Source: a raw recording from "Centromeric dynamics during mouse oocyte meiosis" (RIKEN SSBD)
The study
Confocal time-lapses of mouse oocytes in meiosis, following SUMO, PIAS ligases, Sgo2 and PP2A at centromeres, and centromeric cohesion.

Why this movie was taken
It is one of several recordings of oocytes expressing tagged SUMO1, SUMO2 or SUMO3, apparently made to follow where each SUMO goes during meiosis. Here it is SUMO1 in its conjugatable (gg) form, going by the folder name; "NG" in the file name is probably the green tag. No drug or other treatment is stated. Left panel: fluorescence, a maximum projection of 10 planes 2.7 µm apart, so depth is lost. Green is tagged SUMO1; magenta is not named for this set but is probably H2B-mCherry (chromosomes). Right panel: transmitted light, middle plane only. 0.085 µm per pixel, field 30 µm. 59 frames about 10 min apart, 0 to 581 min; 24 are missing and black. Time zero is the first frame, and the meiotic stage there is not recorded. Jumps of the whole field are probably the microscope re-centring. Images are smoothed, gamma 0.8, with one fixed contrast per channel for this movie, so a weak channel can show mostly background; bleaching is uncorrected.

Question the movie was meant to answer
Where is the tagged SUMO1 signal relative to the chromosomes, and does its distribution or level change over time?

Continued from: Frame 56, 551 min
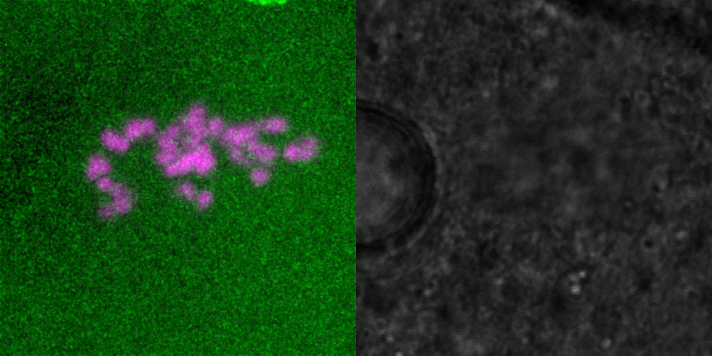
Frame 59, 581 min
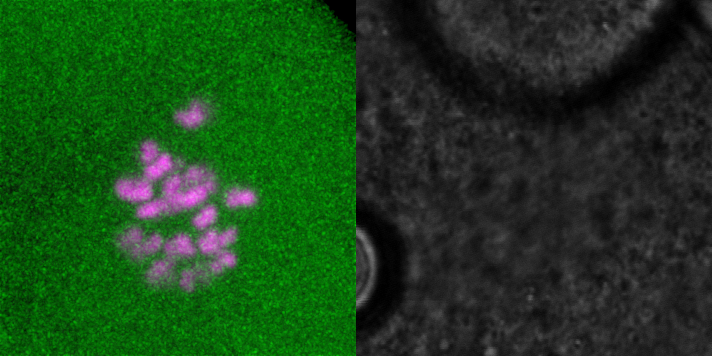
The oocyte is probably in prometaphase II, its sister pairs being pushed apart and then partly regathered as a new spindle forms. By 561 min the chain has become a core about 11 × 9 µm, with several bodies set apart and the farthest two about 21 µm from each other. By 581 min all but one, about 5 µm away, lie in a looser group about 12 × 12.5 µm. Microtubule pushing followed by kinetochore capture would explain this, but rotation and the 20-min gap prevent tracing individuals. Two-lobed bodies still fit cohered sisters, and no plate exists.

SUMO1 shows no chromosomal or pole-like foci. Its bright body is out of view, so its fate is unknown. A large granular sphere nearby, possibly the polar body, shows no bright SUMO1 in its visible part. The haze rises by about a further fifth and ends at the oocyte edge, supporting cytoplasmic SUMO1. Overall, SUMO1 moved from chromatin and a nuclear patch to perichromosomal bodies, then to diffuse signal and probable midbody, without stable centromeric enrichment.

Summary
Meiosis I parts homologous chromosomes while centromeric cohesion keeps sister chromatids together for meiosis II. This oocyte was probably in early prometaphase I at 0 min, with SUMO1 on its condensed chromosomes and in a brighter patch among them. The chromatin signal was gone by 20 min, and by 50 min the patch had almost gone and separate bivalents were spreading. They formed a ring by about 120–140 min, while SUMO1 gathered from a faint outline around the set into changing bodies outside them. Most elongated bivalents shared a tilt by 230 min, and from 270 min the chromosome field contracted, probably as kinetochores pulled along a bipolar spindle. SUMO1 in the bodies peaked at about 190 min, had lost most of its signal by 250 min and was gone by 311 min. A broad, loose metaphase-like array persisted to 431 min. Homologues had separated by 451 min, and a boundary lay between the sets at 491 min, when a SUMO1 streak appeared beside it. The retained chromosomes stayed condensed and spread by 551 min, then partly regathered by 581 min, probably in prometaphase II. Spindle microtubules, cohesin and its protectors were never labelled, so their roles come from other work.

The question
The movie answers this partly. The location and level of the SUMO1 signal do change. It lies on and between chromosomes at 0 min, mostly outside them as bodies from 60 to about 290 min (140 and 230 min show this well), and without foci from 311 to 451 min. It is beside the division boundary at 491–511 min, with a weak excess on the packed retained chromosomes at 491–521 min. The diffuse signal falls to a low around 270–350 min, then climbs, and at 581 min fills the ooplasm up to its edge. The bodies' contacts with chromosomes were few and usually short-lived, so stable centromeric enrichment is unsupported. Weak or brief centromeric SUMO1 could still be missed: there is no centromere marker, depth is lost, and planes are 2.7 µm apart. Free and conjugated SUMO1 cannot be separated, and the bodies' identity remains unknown.

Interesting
1. SUMO1 bodies, some with dim centres, round up outside the chromosomes and fade, losing most of their signal before the chromosome field contracts. Two other SUMO1 oocytes, which began with an intact nucleus outlined by SUMO1, also formed peripheral sheets that became spheres and vanished; one SUMO2 oocyte, at its own contrast, showed none. That leans toward envelope remnants, since SUMO1–RanGAP1 sits at nuclear pores and annulate lamellae [PMC4671610], but pole-associated material is not excluded. I am confident of the loss from view, but not of identity or cause. Pericentrin, RanGAP1 and nucleoporin co-labelling with finer z-sampling, plus SENP inhibition, would test this.

2. SUMO1 reappears beside the division boundary after anaphase, suggesting modified midbody proteins. In another SUMO1 oocyte an arc and spots lie between the daughters, and a bright body later sits next to the polar-body chromosomes; a SUMO2 oocyte has a similar late body, so this is not special to SUMO1. Its appearance is clear, but midbody identity is only moderately likely. Tubulin and MKLP1 labelling, a wider field and non-conjugatable SUMO1 would distinguish conjugation from trapping.

3. Diffuse SUMO1 rises strongly by 581 min, doubling between 491 and 511 min, which bleaching cannot explain. Other dividing oocytes of the set rise late too, including the SUMO2 one, so imaging depth in this movie alone is an unlikely cause. Continued synthesis or deconjugation is possible; autofluorescence could contribute. The rise is clear, its cause is not. Uninjected controls, total-tag measurements and blots of free versus conjugated SUMO1 would help.

